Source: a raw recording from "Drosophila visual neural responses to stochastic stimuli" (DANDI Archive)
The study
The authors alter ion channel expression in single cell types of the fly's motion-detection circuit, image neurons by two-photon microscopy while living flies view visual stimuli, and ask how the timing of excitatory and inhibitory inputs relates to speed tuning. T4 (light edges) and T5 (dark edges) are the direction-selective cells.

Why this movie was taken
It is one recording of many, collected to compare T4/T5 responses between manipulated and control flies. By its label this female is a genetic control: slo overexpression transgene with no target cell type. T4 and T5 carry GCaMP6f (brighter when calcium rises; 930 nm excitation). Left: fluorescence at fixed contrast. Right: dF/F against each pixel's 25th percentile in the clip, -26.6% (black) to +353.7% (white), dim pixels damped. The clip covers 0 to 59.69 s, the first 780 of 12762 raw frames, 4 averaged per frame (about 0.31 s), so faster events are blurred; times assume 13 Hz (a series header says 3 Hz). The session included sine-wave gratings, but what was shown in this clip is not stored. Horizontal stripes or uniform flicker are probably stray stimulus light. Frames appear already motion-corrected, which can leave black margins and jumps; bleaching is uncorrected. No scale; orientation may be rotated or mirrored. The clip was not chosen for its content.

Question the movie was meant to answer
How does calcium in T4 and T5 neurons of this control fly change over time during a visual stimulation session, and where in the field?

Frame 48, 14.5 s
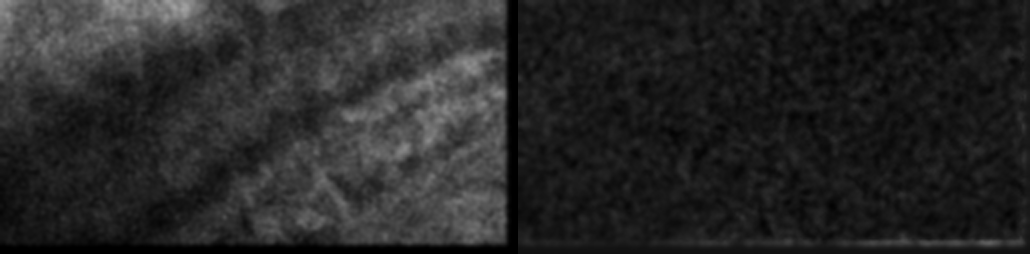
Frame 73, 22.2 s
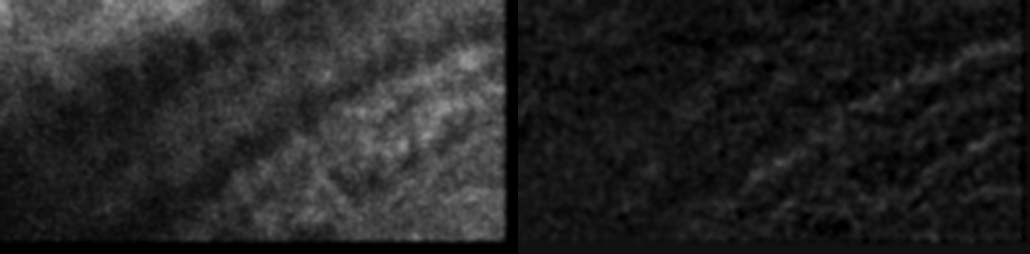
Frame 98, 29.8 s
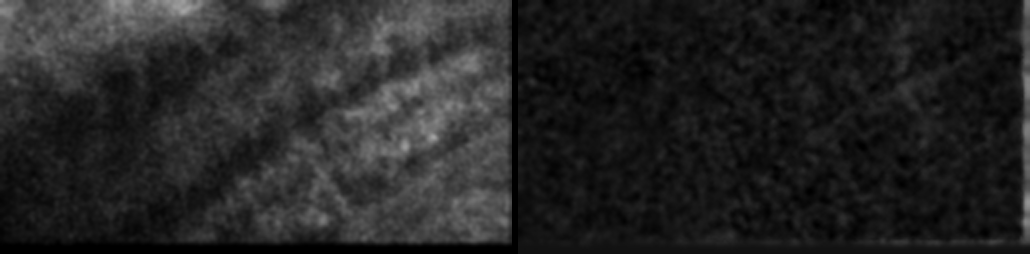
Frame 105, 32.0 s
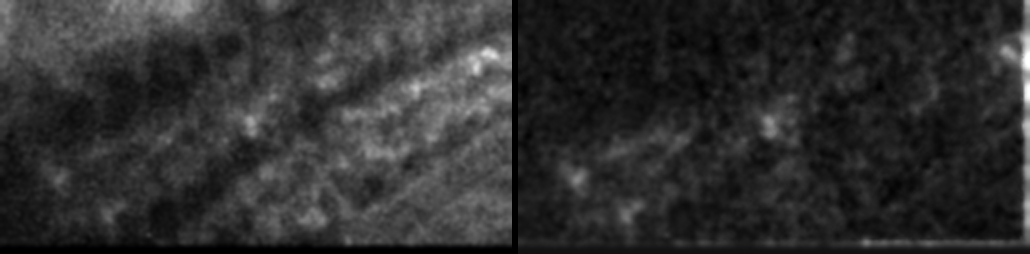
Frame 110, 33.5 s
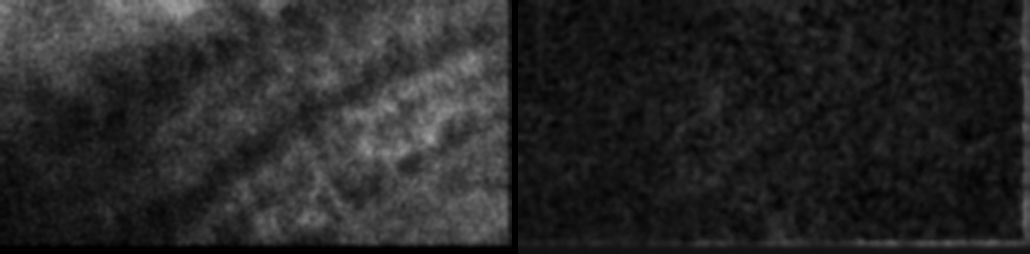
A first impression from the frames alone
One far-edge terminal group fires at nearly equal intervals of about 25.5 s, late in the last two bouts. Seen: what looks like the same compact site lights up at 8.3 s, at 33.8-34.2 s and at 59.4-59.7 s, intervals of about 25.5 s. The far-end varicosity across the gap leads at 30.8 s and 56.3 s, again 25.5 s apart, so the far-edge site follows by about 3 s both times. The notes treat the 34 s event as a second drive of the same cells and do not link the three. Inference: a repeating stimulus cycle with this terminal responding at a fixed phase, which supports a visual origin more directly than the stray light. Against this, a site at about the same place is also active at 0.3 s, off this schedule, and most other sites do not repeat.

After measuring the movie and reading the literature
Fly motion terminals fire as background light rises
In one fly, a small group of motion-detecting nerve endings lit up in three separate episodes, each around a rise in a slow background-light cycle that six flies share, so it is probably answering the visual stimulus and not keeping a 25.5-second rhythm of its own.

T4 and T5 terminals report local motion, so a terminal group should fire when a moving contrast crosses its patch of the visual field. The first reader saw one group fire at 8.3, 34 and 59.5 s and inferred a stimulus cycle of 25.5 s.

The limits come first. There is no stimulus log, and the full 12762 frames were not available. This fly's overall activity does not match that of the other five (r -0.10, p 0.62), and the site's four episodes are not significantly phase-locked to a 24 s cycle (p 0.26). The visual reading rests on three episodes in one fly.

The site is real: 3 of 3 reported events come from the same spot within about one original pixel, with dF/F of 0.8 to 1.2 and z of 7 to 11 over its surround. But it fires six times, including 0.3-0.6, 32.6 and 58.15 s. With six events, an equally even triplet arises by chance in about half of simulations. The supposed leader is two separate places, and tiles active in both late bouts most often repeat after 24.6 s. The exact interval and the fixed phase fail.

The idea of a visual cycle has better support elsewhere. Dark tissue in 6 of 6 movies carries one slow waveform at the same times (quiet-frame r 0.85 to 0.96, no circular shift as high). Here its size does not grow with tissue brightness, which fits stray light; in one other fly tissue signals clearly mix in. Its period is about 24 s but broad (23 to 26.5 s), and not measurable in one movie. In 3 of 3 episodes after the start, the light clock built from the other flies was rising, a test devised after the fact. In 5 of 5 other flies activity follows a common schedule, so the stimulus evidently drives such cells at this stage of the session.

Within the two late bouts activity moves from left to right (rho 0.62, 0.64). That a border sweeps across a retinotopic map is inference, as is a change of direction between cycles.

Processing: averaging four frames blurs times to 0.31 s and may merge events; saturation caps amplitudes; the clip holds 2.5 cycles and cuts the last event. None of these would create a local varicosity event, since I used the fluorescence panel, not the percentile-based one. The short excerpt did make the equal spacing look better than it is.

The source paper could not be opened; its record is silent. The nearest paper opened, PMC13211874, shows moving edges at the start of each T4/T5 recording. Nothing biological is left as new. Shared stray light may serve as a stimulus clock where the schedule was not stored.

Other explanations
(1) Spontaneous or state-dependent bouts that fall by chance on light rises: about 15%. For: this fly's activity does not match the other five; bout size varies (0.5%, 7%, 19% of area); only three informative episodes. Against: 3 of 3 on a rise; the same preparation follows a common schedule in 5 of 5 other flies.
(2) A private 25.5 s rhythm of this terminal: about 2%. For: one near-even triplet; the light period is too broad to exclude 25.5 s (r 0.76 there, 0.81 at 24.0). Against: extra events at 32.6 and 58.15 s, 49% chance rate.
(3) Motion, focus or registration artefact: about 1%. Against: same varicosity, local-surround subtraction, decay over several frames.
(4) The shared waveform is something other than stray stimulus light, such as an effect tied to the start of acquisition: about 5%. For: all clips start at the same point of the session. Against: it falls and rises again.
(5) A fixed phase precise to a fraction of a second: not supported; events come in pairs and spread over about 3 s.

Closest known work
Nearest: PMC13211874 (opened, passages). T4/T5 recordings always start with light and dark edges moving in four directions, and terminals are selected from responses averaged over repeats. Same: repeated visual responses of T4/T5 terminals at session start. Differs: another laboratory, known stimulus, no stray-light clock. 
PMC8769539 (opened, passages): GCaMP6f in retinotopically organised T4/T5 terminals, edges at 20 deg/s shown at least twice per direction. Same: local, ordered responses. Differs: stimulus known; direction tuning studied. 
PMC5047565 (opened, passages): T4/T5 terminals respond to gratings in layers. Differs: response regions rather than timing of single sites in the passages read. 
PMC5582866 (seen in search only): directional tuning of T4/T5; not opened. 
Left as new: nothing biological; only the practical use of shared stray light as a stimulus clock.

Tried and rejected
Interval regularity as evidence: rejected by simulation. 
Whole-field autocorrelation at 25.5 s: 0.09 here, negative in the other five. 
Agreement of this fly's activity with the others: none (r -0.10), while the same measure gives 0.55-0.83 in the other five. 
Activity against light slope: p below 0.05 in only 1 of 6 movies. 
Phase-locking of four episodes: p 0.43, 0.26 and 0.19 at 23.1, 24.0 and 24.6 s; of six non-independent events: p 0.15, 0.07 and 0.04. 
Light period: 23.7-25.2 s in 5 of 6 movies over all frames but absent in rec_15983351 (r 0.01 at best, -0.45 at 25.5 s); in quiet frames 22.8-26.5 s in 5 of 6 and not measurable in that movie. It therefore cannot itself exclude 25.5 s. 
Additive light: slope does not rise clearly with brightness in 4 of 6; it rises slightly in rec_15982636 (19.1 to 22.0) and falls below zero in rec_15982185 (13.6 to -4.5, 66% of tiles positive), so tissue signals mix in. 
Pattern repetition: bouts 2 and 3 reach r 0.59, but 8.3 s reaches only 0.22 with bout 2 and 0.14 with bout 3. 
My first light proxy contained calcium during bouts; repeated with quiet frames and the other flies' clock. The first registration script failed.

